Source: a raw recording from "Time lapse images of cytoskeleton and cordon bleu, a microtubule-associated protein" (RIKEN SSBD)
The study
The authors ask how microtubules affect condensate formation and actin assembly by the actin nucleator Cobl (cordon-bleu) at epithelial junctions. They combine live imaging of cells with cell-free assays of purified proteins.

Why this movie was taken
It is one of a set of TIRF actin polymerization assays; the others listed include actin alone and actin with microtubules but no Cobl. There are no cells. Rabbit skeletal muscle actin monomers (1 µM, 20% labelled with Alexa Fluor 488) are mixed into polymerization buffer with 100 nM full-length FLAG-tagged mouse Cobl and 8 µM taxol-stabilized microtubules (concentrations from the general protocol). Grey is actin; Cobl and microtubules are present but not imaged. Inactivated (NEM) myosin on the glass tethers filaments, in 0.5% methylcellulose at room temperature. TIRF shows only actin close to the glass. Single panel, 82 µm wide, 0.16 µm per pixel; 91 frames, 10 s apart, 0 to 15 min, though some frames appear to be repeats. The delay from mixing to the first frame is unknown. Lightly smoothed, fixed contrast, no bleach or drift correction; brightness is not comparable between movies.

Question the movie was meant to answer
How do the number, length and arrangement of actin filaments change over time when Cobl and microtubules are both present?

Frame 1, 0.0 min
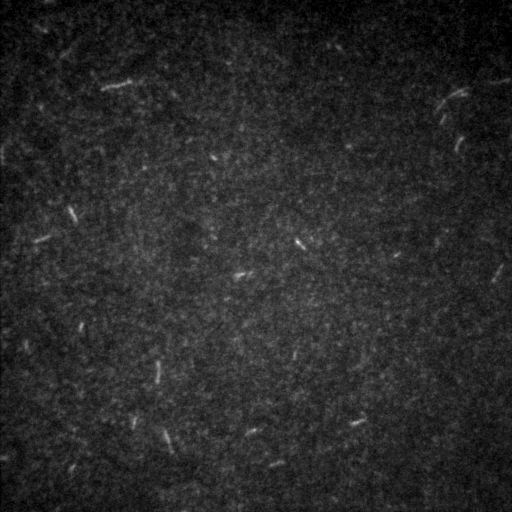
Purified actin is beginning to assemble here, with two unseen partners in the mix: Cobl, which binds actin monomers through its three WH2 domains and is known to promote nucleation, and taxol-stabilized microtubules. Spontaneous nucleation is the slow step because actin dimers and trimers fall apart easily; once a nucleus survives, the filament elongates mainly from its barbed end. A nucleator should therefore raise filament number, whereas changes in elongation would alter length. The experiment asks whether microtubules, which may gather Cobl into condensates, change how many filaments form and where.

Assembly has already started: roughly two dozen filaments lie scattered and separate, most about 2-4 µm long and the longest near 5 µm. At 1 µM actin, growth of about 1.5 µm per minute is expected from other work, so these filaments are probably one to a few minutes old, consistent with an unrecorded delay after mixing. Most actin is probably still monomeric, contributing to the diffuse haze. The filaments point in various directions and show no clear bundles or asters; a few small bright spots could be very short filaments or actin clusters. Without a microtubule or Cobl signal, this frame cannot show whether either partner seeded them.

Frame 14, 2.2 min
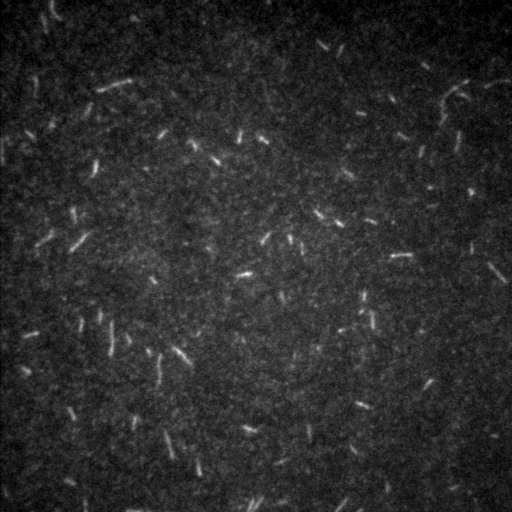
Filament number is now rising much faster than filament length: roughly two dozen filaments have become about 65-75, most still only about 2-4 µm long. This fits continuing nucleation, which Cobl may promote, but number here also includes capture by the tethering myosin. A filament over 5 µm long in the lower left appeared within about 20 s, too fast for growth, so it must have drifted into the imaged layer already formed; others vanish or pivot, showing loose attachment.

Filaments that can be followed elongate slowly. The long upper-left one gained less than 1 µm and the central one barely changed. One right of centre first lengthened to about 2 µm, stayed there from 1.0 to 1.7 min, then doubled to about 4 µm in a single step at 1.8 min; that is far too fast for subunit addition, so a second short filament probably joined it end to end or was caught in line. Steady rates, from near zero to about 0.4 µm/min, fall well below the 1.5 µm/min I assumed, so the first filaments may be older than I estimated. Monomer binding by Cobl, blocked ends or less active actin could slow growth. Filaments remain scattered, without obvious bundles or microtubule-like tracks.

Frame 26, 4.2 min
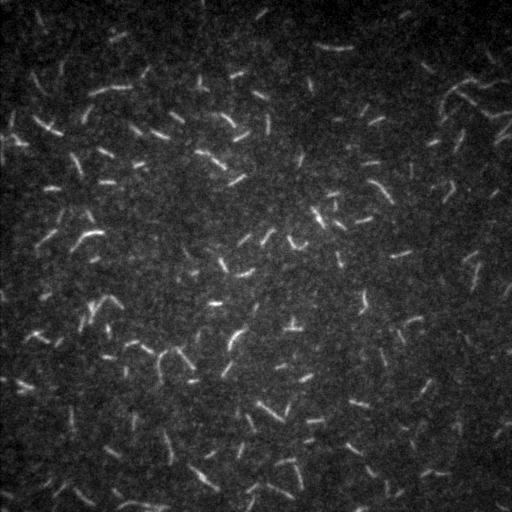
Actin filaments are still accumulating faster than they lengthen: their number rises steadily from about 65-75 to roughly 120, most only 2-4.5 µm long. This fits ongoing nucleation, possibly aided by Cobl, although filaments captured from solution by myosin also add to the count.

Elongation remains slow and uneven. The long upper-left filament gains about 1.4 µm at its left end while its right end stays put, as expected for barbed-end growth. The right-of-centre filament has gained nothing since its sudden doubling, so some ends are not adding subunits at all. Blocked ends, or monomers held by Cobl, could explain this.

Some filaments swing about a tether, and others come and go nearby, making transient V, T and Y shapes. These are probably chance contacts rather than branches, since the listed mix has no Arp2/3. One left-hand filament now has a brighter, bent segment where another lay across it, perhaps local overlap. No sustained bundles or microtubule-like tracks appear.

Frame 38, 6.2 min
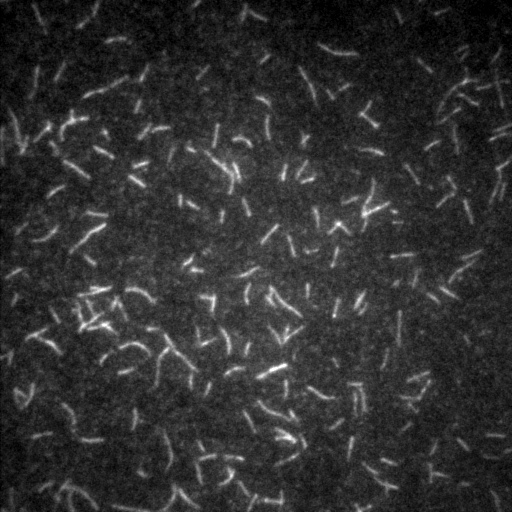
Nucleation and surface capture are still adding filaments, from roughly 120 to about 150-160, while elongation stays slow but is now clearer. Filaments that held their place and grew each gained about 0.5-1 µm: the long upper-left one is now about 8 µm, and two central ones grew from about 3.6-3.8 to 4.1-4.4 µm. At roughly 0.3-0.5 µm/min this remains slow, perhaps because some monomer is inactive or held by Cobl. The right-of-centre filament still has not grown since 1.8 min, so its ends may be blocked or held.

Crowding makes encounters more frequent. Left of centre, a few filaments became a small mesh by 4.8 min that persists while its members rearrange, and an inverted V below it held throughout. Above centre, a second and a third filament meet the end of an older one at 5.0-5.5 min and stay with it. I earlier called such contacts transient; some are not. Shared tethers or entanglement could hold them, and unseen Cobl or microtubules might, but nothing here shows it. Nearby, a short bright filament swings about 90° around one fixed point, indicating a single tether. Elsewhere filaments remain scattered, without long bundles or tracks.

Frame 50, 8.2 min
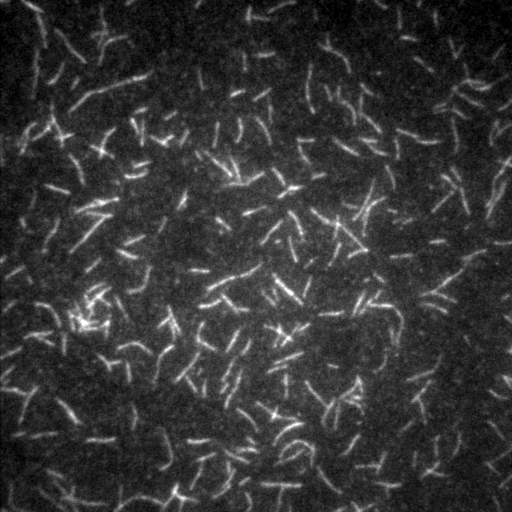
Actin filaments are now lengthening in two ways: slowly by adding subunits, and abruptly by meeting one another. An anchored central filament gains only about 0.4 µm per minute, while one right of centre still has not changed. In contrast, another near the centre goes from about 4 to 10 µm within 20 s at 6.5 min, when a second filament settles in line with its end; the two then stay joined. The long upper-left filament gains about 2 µm at its left end in one step at 7.3 min and keeps it, and reaches about 14 µm at 8.2 min where a short filament lines up with its right end. Subunit addition could not do this, so filaments probably joined end to end, overlapped, or were captured in line. Contact does not always mean true annealing: the inverted V loses its longer arm by 6.3 min, and the central strand touches and leaves a neighbour at its free end.

Nucleation and capture lift the count to roughly 200. The left-hand mesh stays in place and gains filaments, becoming brighter without contracting. Shared tethers, entanglement or an unseen Cobl-microtubule focus could explain it. Elsewhere crossings multiply, but no long parallel bundles form.

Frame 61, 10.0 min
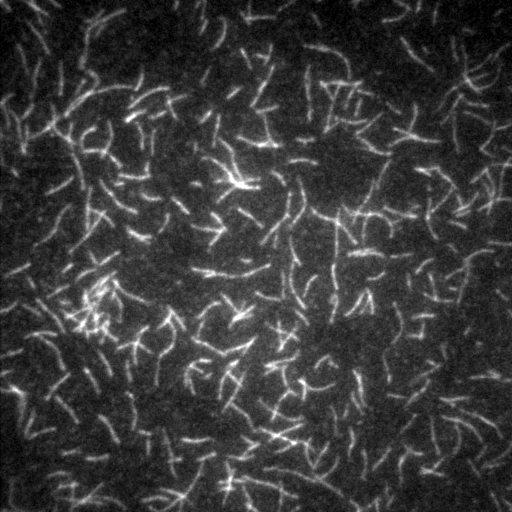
The actin is shifting from scattered filaments toward a loosely connected network, as added filaments and longer polymers make encounters more likely. Crossings now make my count unreliable, so continued nucleation is harder to judge.

Some joins last and others do not. By 8.8 min the inner arm of a newer inverted V left of centre and the filament below it form one curved strand that stays continuous, consistent with annealing or stable overlap. In contrast, the long central filament swings onto a short neighbour, separates by 9.3 min and touches it again now. Right of centre, a nearly straight, uneven line about 17 µm long is complete by 9.7 min. Its upper 7-8 µm was already there at 8.8 min, and two shorter filaments then fell in line below it, with a gap still visible between them. That is too fast for elongation; filaments probably aligned end to end or were captured, perhaps along an unseen microtubule.

Above centre, several filaments have converged on a bright focus since about 9.2 min, at the spot where two or three had stayed in contact since about 5.5 min. Shared tethers or a Cobl-microtubule cluster could hold them. The left-hand mesh has spread to about 10 µm with filaments projecting outward.

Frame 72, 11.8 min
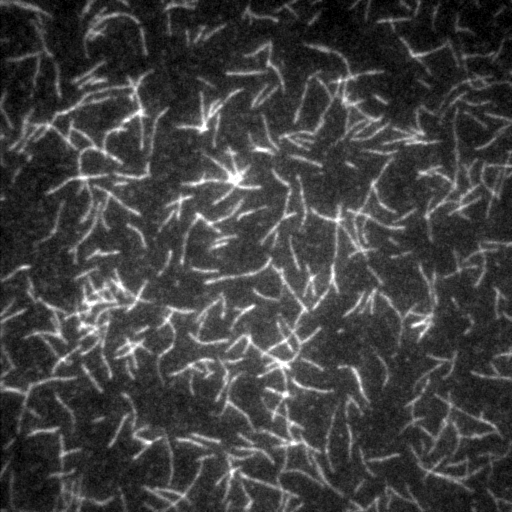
Some filaments are now held together at points, giving small asters, while side-by-side and end-to-end contacts often fail. The focus above centre stays put as its arms swing and increase from about six to eight or nine, making a brighter hub. Arms could be captured by their ends or grow from the hub; a Cobl-microtubule cluster is one candidate, but clumped myosin or entanglement would look similar. A second fan begins nearby by 11.0 min and gains filaments, and a bright crossing develops below centre.

Not every focus lasts: the star near the upper right has dispersed, and the left-hand mesh has opened further. The long line right of centre also lost its lower part, which swung aside and left about 13 µm. That weakens my suggestion of a microtubule track and favours loosely aligned filaments. The long central filament has again parted from its short neighbour, so they never annealed. Crossings still prevent a reliable nucleation estimate.

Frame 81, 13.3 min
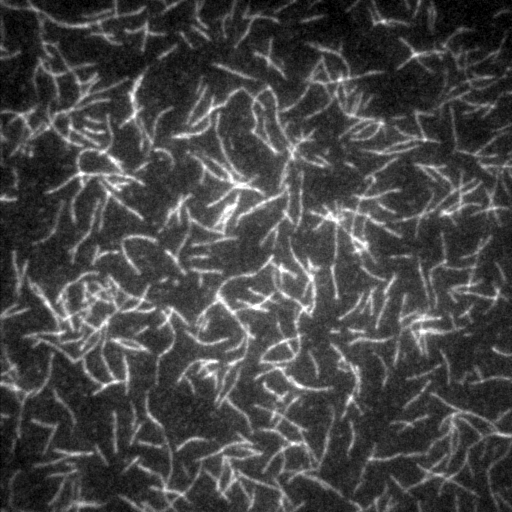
The points that gather actin are turning over while filaments keep accumulating, so these junctions hold only loosely. The hub above centre keeps its place within about 2 µm, but its arms sweep to one side by 12.3 min and it dims somewhat from a radial aster into a fan. The second fan and the bright crossing below centre have dispersed, so some foci last only a minute or two.

Others are gaining filaments: the crossing right of centre now carries many short arms, and a new star of about five arms has formed near the top right by 13.0 min, around a crossing already present at 11.0 min. It lies about 8 µm from the star that dispersed earlier, which has not returned. Exchange like this suggests weak, multiple contacts, through clumped myosin, entanglement or perhaps Cobl on microtubules.

Between 12.8 and 13.0 min, several side-by-side filaments appear below the hub and then pack into a bright bundle about 6 µm long. That is too fast for growth, so they were probably captured or swung together. The long central filament briefly rejoined its short neighbour, then parted again.

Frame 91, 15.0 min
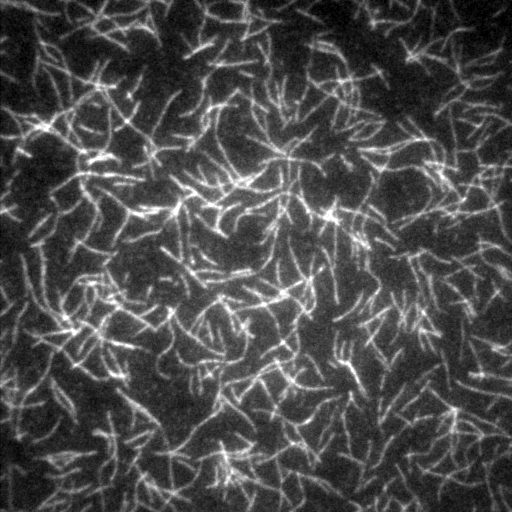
Actin is ending the movie as a denser, loosely connected network whose foci and filaments keep rearranging. The bright bundle below the hub frays by 13.7 min and separates into splayed filaments by 15.0 min, so it was only a transient gathering without firm crosslinking. A curved strand about 17 µm long likewise aligns by 13.8 min and is in pieces by 14.2 min, as expected for touching rather than annealed filaments.

The hub keeps its place while its arms change, and a focus to its upper right opens into an aster. Filaments between the hub and a cluster to its left now form an almost continuous chain. Brighter foci also develop in the upper left and near the bottom. The crossing at the top of the long line right of centre stays bright and gains filaments, while a second many-armed crossing, farther right and lower, opens into nearly parallel filaments.

Over 15 min, filament number clearly rose, most filaments stayed short, and scattered actin became interconnected. This is consistent with Cobl-assisted nucleation, but myosin capture contributes; only the controls and a Cobl or microtubule signal could assign the foci to either partner.

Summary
Actin monomers assemble into filaments through slow nucleation followed by elongation, mainly at barbed ends. Cobl can promote nucleation and bind monomers, while tethering myosin captures filaments at the glass. Growth had begun before 0 min, when about two dozen short, separate filaments were present. Their number rose to about 65-75 by 2.2 min, 120 by 4.2 min and 200 by 8.2 min. Anchored filaments grew slowly and unevenly, at about 0-0.5 µm per minute, and most stayed short. Sudden gains, such as one from about 4 to 10 µm at 6.5 min, reflect joining, overlap or capture.

From about 8 min, encounters organized the actin. A left-hand mesh gained filaments, then opened; a hub above centre, built on a contact present since about 5.5 min, became an aster by 11.8 min and a looser fan by 13.3 min. A bundle formed near 13.0 min and had splayed by 15.0 min. Actin ended as a dense, loosely connected network with foci still rearranging.

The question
Partly answered. With Cobl and microtubules present, surface filament number rose about eightfold between 0 and 8.2 min; by 11.8 and 15.0 min density had clearly increased further, but crossings prevented reliable counting. Most countable filaments remained a few micrometres long, with modest growth and some longer joined or overlapping strands. Arrangement changed from scattered filaments at 0 and 4.2 min, through local meshes at 8.2 min, to asters and a connected network at 11.8 and 15.0 min. No lasting long bundles or clear microtubule tracks formed.

Companion movies support more actin assembly with both partners. Total filament length detected at 8.2 min was about 1,350 µm here and 1,070 µm in one replicate, against 240-370 µm in two actin-only movies and 350 µm with microtubules alone; at 15.0 min it was about 2,900 and 2,100 µm against 350-1,330 and 1,260 µm. A second microtubule-only movie, of uncertain timing, stayed lower (about 610 µm at its end). The unknown mixing delay limits the comparison, but the replicate began almost empty, like the controls, and still overtook them. Nucleation and capture remain unseparated, and without a Cobl-only movie the microtubules' share cannot be assigned.

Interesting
First, surface filaments accumulated almost linearly, about 20-25 per minute through 8.2 min. Nucleation plus capture may have stayed nearly constant without severe monomer depletion. Confidence is moderate, because counts are approximate and filaments also leave. Tracking each arrival's initial length, and varying Cobl and myosin separately, would distinguish birth from capture.

Second, anchored filaments grew more slowly than I expected for 1 µM actin, but Cobl is not needed to explain this: tracked filaments gained a median of about 0.3 µm per minute here, 0.2 in one actin-only and one microtubule-only movie, and almost nothing in a second actin-only movie. Less active actin or surface attachment are likelier causes. A Cobl WH2 fragment severs filaments in vitro (PMC4559358), which might help keep them short, though I did not see clear severing. Cobl titration and two-colour barbed-end labelling would test it.

Third, some foci kept their place while exchanging filaments, suggesting weak, multivalent attachment. Clusters of several filaments also formed and lasted for minutes in actin alone, so neither Cobl nor microtubules is required; clumped myosin or entanglement is enough in principle. They were fewer there, but so were filaments. Imaging labelled Cobl and microtubules, and changing myosin density or methylcellulose, would show whether either partner adds to them.

